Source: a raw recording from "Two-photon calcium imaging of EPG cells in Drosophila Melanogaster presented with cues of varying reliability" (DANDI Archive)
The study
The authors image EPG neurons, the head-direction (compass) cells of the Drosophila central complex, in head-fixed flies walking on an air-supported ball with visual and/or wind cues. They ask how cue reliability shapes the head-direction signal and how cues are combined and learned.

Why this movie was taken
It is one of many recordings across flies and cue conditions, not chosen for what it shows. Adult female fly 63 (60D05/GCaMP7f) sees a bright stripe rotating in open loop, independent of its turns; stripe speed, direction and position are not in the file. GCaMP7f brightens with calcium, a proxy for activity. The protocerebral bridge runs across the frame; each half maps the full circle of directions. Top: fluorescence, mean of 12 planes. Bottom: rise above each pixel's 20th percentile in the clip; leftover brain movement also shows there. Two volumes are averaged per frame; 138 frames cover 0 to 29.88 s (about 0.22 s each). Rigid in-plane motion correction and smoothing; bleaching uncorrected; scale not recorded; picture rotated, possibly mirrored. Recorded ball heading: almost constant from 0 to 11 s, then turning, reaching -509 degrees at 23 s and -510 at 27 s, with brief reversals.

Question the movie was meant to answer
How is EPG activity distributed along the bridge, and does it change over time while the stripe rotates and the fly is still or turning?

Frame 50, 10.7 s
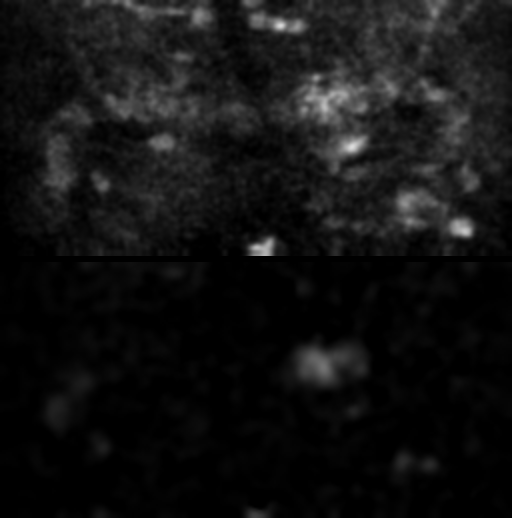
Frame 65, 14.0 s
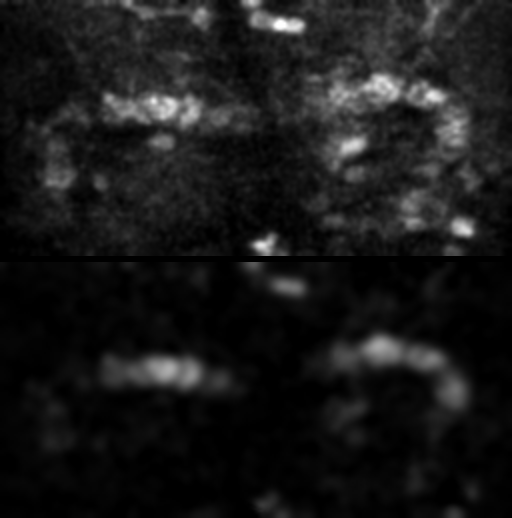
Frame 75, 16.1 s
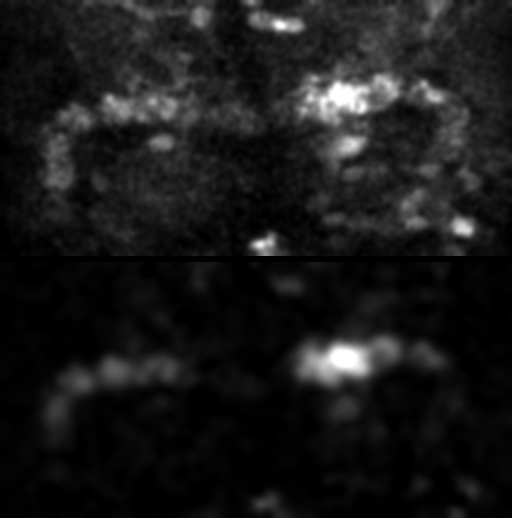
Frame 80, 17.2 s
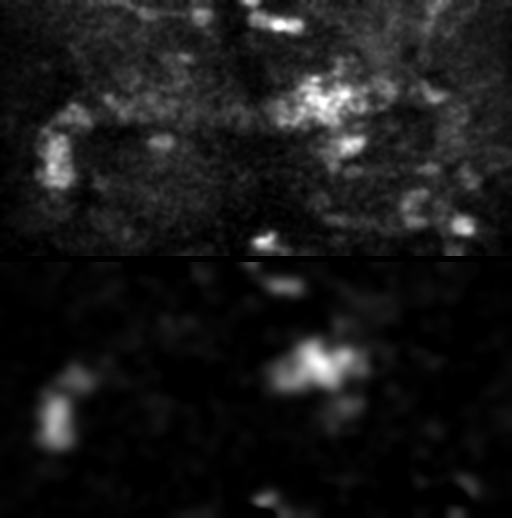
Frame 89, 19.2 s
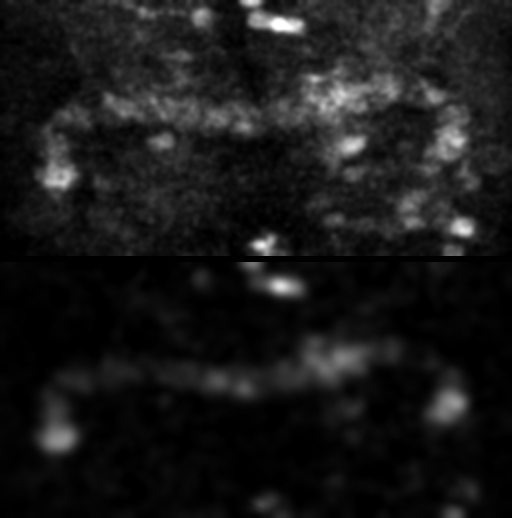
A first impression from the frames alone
At movement onset the bump runs backward by about half the ring, passing through a nearly ring-wide state. Frames: activity sits at the first half's outer end and the second half's inner part until about 12.2 s. Around 12.6 s faint activity appears on the forward side of the seam. By 13.5 s much of the first half is weakly active. By 14.0 s the second-half copy has spread outward and the first-half copy has concentrated in its middle-to-inner part. This is the only backward passage in the clip. Known: PEN input shifts the bump with turns, and ring-neuron input pulls it toward landmarks. Inference: the bump lingered while the stripe moved on. A conflict of nearly half a circle was then settled the backward way round, perhaps because early turning biased the choice. Heading changed by only about 75 degrees, so turning alone does not easily account for the distance. The 14.0 s bump also sits further inward in the second half than at the matching phase near 19.8 s, as if it approached the stripe position from the other side.

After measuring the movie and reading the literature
Fly's compass signal once hops the wrong way round
While a stripe circled a fly, its compass signal hopped between two roughly opposite directions twice per circuit, and one of ten hops, soon after the fly began to turn, clearly went round the ring the opposite way; whether the turning caused this is untested.

The needed test came out against the causal story, so it goes first. If turning chose the bump's route, hops during turns that push backward should tend to go backward. In this movie 1 of 4 did, and route does not correlate with turning here (rho -0.02) or in the same fly's faster-stripe movie (0.07). With heading given once per second, stripe position missing and few hops near exact opposition, a conditional effect near 180 deg remains untested.

What is seen is sound for one event. At 12.65 s the bump sits at 28 deg, then moves the unusual way through 66, 85 and 137 deg to 196 deg by 13.96 s. A patch of bridge inactive in both end states brightens from 28 to 74 units and fades; a mixture of the end states explains only 23-49% of the middle frames. In the gap test it is the only clear backward hop of ten under four of five settings; in raw units none reaches the threshold. The state is broad, 11 of 16 bins, but frame 21 is as broad with the fly still.

Could processing produce it? Rigid shifts are at most 0.5 px and saturation is negligible. Averaging two volumes and twelve planes, with slow calcium decay, would broaden the mid-hop state and may contribute to the ring-wide look. It would not by itself light the in-between patch. The 30-s excerpt limits the count to ten hops.

The setting is ordinary for this movie. The bump makes two large hops per 5.86 s cycle, still or walking; a stripe near 60 deg per second is inferred. The 13.7 s hop was at most 0.3 s late and its starting phase matched other cycles, so lingering is not supported. Its forward distance, 184 deg, was the largest of ten, so small influences could decide the route.

Turning remains a candidate: in a closed-loop movie of another fly, phase follows heading with slope -0.99, which makes negative turns push backward if the pictures share a sense, and the first 50 deg of drift fits. The later step is larger than turning explains. At 19.2 s a similar turn was starting and the bump went forward.

No other movie clearly repeats the event. Apparent returns in the faster-stripe movie fail the route tests.

The paper mentions open-loop rotation only in Methods, for a figure not viewable. Nearest is PMC5440168, where turns move the bump and cue jumps reset it. What is left is one backward hop, cause unknown.

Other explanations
1. Turning broke the near-tie, the first reader's reading: 30%. For: in closed loop (fly 39) phase v heading has slope -0.99, so negative turning pushes toward higher phase, 'backward' here; the early drift fits. Against: 1 of 4 hops with that push went backward; at 19.2 s, also near half a ring (156 deg), a similar turn was starting and the bump went forward; no correlation in either movie. It also assumes fly 63's picture has the same left-right sense as fly 39's. Decisive test not possible here: stripe position, sub-second turning and many near-180 deg conflicts with both turn signs.
2. Two-state cross-fade blurred by calcium decay and averaging, without travel: 12%. For: 0.22 s frames, 12-plane mean, slow indicator; route excess modest in raw units. Against: a patch inactive at both ends rises and falls; mixture fits poorly.
3. Stripe reversed or jumped near 12.6 s: ~2%. Against: same schedule before and after; constant-speed blocks in Methods.
4. Brain movement: ~1%. Against: shifts <=0.5 px.

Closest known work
Nearest: PMC5440168 (opened by keyword). P-EN self-motion input moves the E-PG bump with turns, mostly in darkness; it says cue jumps can reset the bump, citing Seelig and Jayaraman 2015 and Kim 2017. Same: both drives. Left as new: only one backward hop at near-half-ring distance; route choice is not in the passages read.
PMC10060160 (opened by keyword): mouse head-direction cells, network gain covaries with reset speed after 90 deg cue shifts; no turn-chosen route in the passages read.
PMC12321575 (source, opened): bump follows or ignores a 120 deg cue shift; no route analysis found.
PMC11365315 (opened by keyword): model, integration to winner-take-all at large conflict.
PMC12724720, PMC10354184 (opened by keyword): no match found.
PMC4704792 and PMC6320684 were tried and not available.

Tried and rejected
Turn sign against route over all hops: no correlation in either movie of fly 63. In rec_15982056 a turn pushed backward in only 5 of 30 hops, so it tests the idea poorly; the short way was backward in 17 of 30, 11 of them against the turn's push, but distances near 180 deg make that label unstable. Backward returns there: my earlier reading from phase and kymograph is withdrawn as a repeat, since mixture residuals favour the forward route in 29 of 30 hops and the gap test finds none clear at the main setting. Full-trace unwrapping: ambiguous near 180 deg. Bump v turn velocity in open loop: near zero or weak. Motion, saturation, duplicate frames: rejected.

